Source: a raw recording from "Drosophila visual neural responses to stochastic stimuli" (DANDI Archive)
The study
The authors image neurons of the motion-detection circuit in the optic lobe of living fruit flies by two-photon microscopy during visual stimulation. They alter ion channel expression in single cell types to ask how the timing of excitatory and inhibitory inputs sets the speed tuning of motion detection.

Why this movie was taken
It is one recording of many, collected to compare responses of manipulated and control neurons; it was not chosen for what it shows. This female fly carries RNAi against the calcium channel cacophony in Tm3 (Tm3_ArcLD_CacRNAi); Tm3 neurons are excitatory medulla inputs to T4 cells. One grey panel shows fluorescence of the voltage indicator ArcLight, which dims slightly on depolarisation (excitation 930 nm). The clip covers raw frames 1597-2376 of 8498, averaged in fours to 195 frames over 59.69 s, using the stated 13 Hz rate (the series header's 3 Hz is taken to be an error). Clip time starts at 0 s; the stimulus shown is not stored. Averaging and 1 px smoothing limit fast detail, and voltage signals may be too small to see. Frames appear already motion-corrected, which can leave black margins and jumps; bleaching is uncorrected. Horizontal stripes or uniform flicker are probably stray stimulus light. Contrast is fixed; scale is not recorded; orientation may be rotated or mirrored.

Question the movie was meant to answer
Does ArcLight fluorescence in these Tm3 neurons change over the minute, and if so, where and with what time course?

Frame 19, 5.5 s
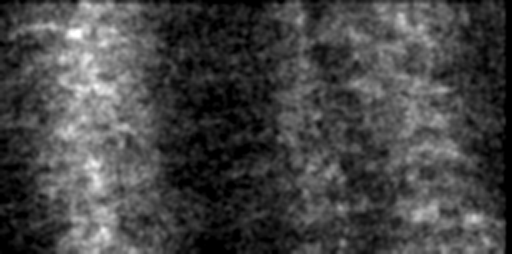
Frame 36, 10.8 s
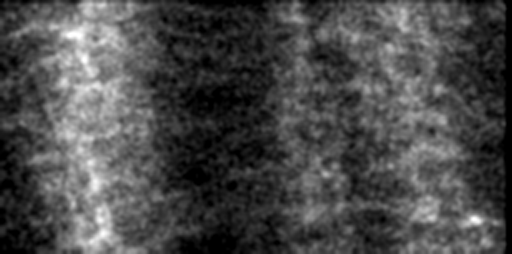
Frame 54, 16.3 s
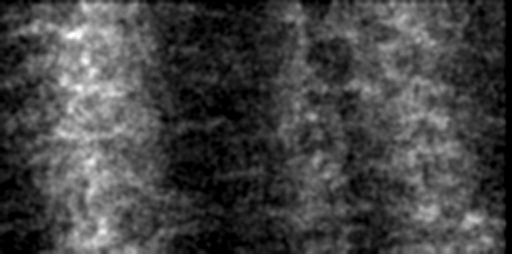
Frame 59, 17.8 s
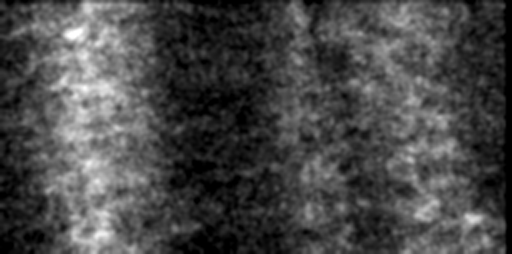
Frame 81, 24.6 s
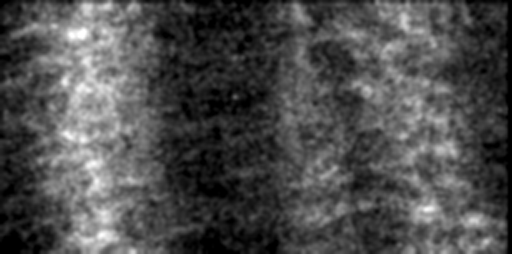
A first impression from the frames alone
Tm3 population dims and recovers on a roughly ten-second cycle, with a response lasting the whole five-second dim half. Frames: falls recur near 5.5, 15.7, 25.8, 36.0, 46.2 and 56.3 s, and each dim state lasts about five seconds with only partial relaxation. Established: ArcLight dims on depolarisation, and in other work Tm3 calcium responses to five-second flashes are transient (PMC6845231). Inference: Tm3 voltage may follow sustained light for seconds while calcium and release adapt, or loss of cacophony may remove calcium-dependent repolarisation and prolong the voltage. Slow pH effects on ArcLight could also lengthen the dim state.

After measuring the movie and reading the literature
Fly Tm3 cells dim on a ten-second cycle
In one fly, a voltage-sensitive dye protein in motion-pathway cells dimmed for about five seconds in every ten, probably in response to a repeating visual stimulus that was not recorded with the data; a second fly showed only weak, short dips.

Two tests that the interpretation needs could not be run: there is no stimulus log, and no control fly under the same stimulus. The claim of a long dim state also failed to repeat in the one clearly different knockdown fly (3 of 5 cycles, mean -0.27%, p = 0.41).

Tm3 cells carry brightness-increment signals to the T4 motion detectors. The first reader saw their ArcLight fluorescence fall and recover every ten seconds. The pixels confirm it: 6 of 6 falls, 10.15 s apart, in all three layers and at all levels. A square wave correlates 0.83 with the trace, and none of 1000 surrogates did as well. The middle layer loses more units than the brighter left layer, against a common gain change. The gap loses far fewer, against stray light as the main cause, although a small additive part is possible. Motion and sharpness explain 23% of variance, yet the rhythm survives their removal. Axial motion remains open, because our test for it could not detect a blur that we added. Averaging and excerpting cannot create the cycle.

The rhythm probably belongs to the stimulus protocol. On the raw-frame clock, a second recording, probably of the same fly, enters the rhythm in phase, with 2 of 2 onsets. A different fly dips at 5 of 6 predicted times, but weakly, and its own best fit differs. The likeliest account is ordinary: a visual step changes Tm3 voltage and ArcLight reports it. Stimulus and polarity are inferred.

In the main specimen the dim state lasts the whole half: late dim is below late bright in 5 of 5 cycles (p = 0.0005), with a clear step up at its end. Without a neutral baseline, this may include hyperpolarisation in the bright half, and fits cannot tell a plateau from slow decay. The three controls show no clear ten-second rhythm, but come from a longer protocol, so nothing follows about cacophony; one gives small borderline values on two of our measures.

Nearest opened paper: Tm3 calcium during five-second flashes has been called transient, while Mi1 peaks then plateaus. Tm3 voltage is known to follow luminance. ArcLight kinetics are much faster than five seconds, so they are an unlikely cause; a slow pH change is untested. The source paper could not be read and may plot such responses.

What remains is a real rhythm, probably stimulus-driven, with a long dim state in one fly. Whether voltage outlasts calcium, or cacophony loss prolongs it, needs identical steps in knockdown and control with calcium and pH recordings.

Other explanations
1. Stimulus-locked axial motion: about 7%. In-plane registration leaves the effect intact. A dim-against-bright structure test found no change (0.9917 against null 0.9919), but it also failed to detect a 1 px blur added on purpose, so it does not count and axial motion remains open. 2. Additive stray light as the main cause: about 3%. Layers change by 35-45 units and the gap by 9.5; but the darkest pixels fall 10 units, so an additive part of up to about 10 units is not excluded. 3. Laser power or detector gain: about 3%. One gain and one offset cannot make the dimmer middle layer lose more units than the brighter left layer, as it does in 5 of 5 cycles. 4. Spontaneous oscillation: about 2%; the shared raw-frame clock argues against it.
For the length of the dim state (given a stimulus): slow pH change about 10%, untested; ArcLight kinetics of tens to hundreds of ms in the tables read are too fast. Loss of cacophony prolonging the voltage about 5%: no matched control, and the other knockdown fly lacks the long dim state.

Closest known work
Nearest opened: PMC6845231 (passages): Tm3 and Mi1 calcium during 5 s full-field flashes; Mi1 transient then plateau within 2 s, Tm3 called transient. Same cell and perhaps a similar step; differs in calcium rather than voltage and in having no cacophony RNAi. It also cites earlier work that Mi1 and Tm3 respond to ON with depolarisation or calcium increase. Left as new: only an ArcLight trace with a long dim state in one RNAi fly. PMC8891015 (passages): patch recordings, Tm3 voltage positively correlated with luminance; noise and edges, not 5 s steps in the passages read. PMC4242678 (passages): ArcLight kinetics, and its signal is not simply a response to environmental pH; not in flies' visual neurons. PMC9474608 and PMC4243710 could not be opened.

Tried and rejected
Global gain, main-cause additive light, in-plane motion, duplicated frames and saturation were tested and do not explain the rhythm. The adaptation model cannot separate a plateau from slow decay. The structure test for axial motion failed its own positive control. Two control movies, rec_15983283 and rec_15983410, gave p = 0.25 and 0.33 at about 10 s. Flicker in the first 36 s of rec_15982989 follows the layers (gap gain 0.01 against 0.16-0.22) but its stimulus is unknown. Processing: averaging four frames (0.31 s) and 1 px smoothing cannot create a ten-second rhythm but hide the true onset speed; one minute holds only 5 full cycles; fixed contrast makes the percentages offset-dependent; motion correction done before we received the data could leave a small locked residue.

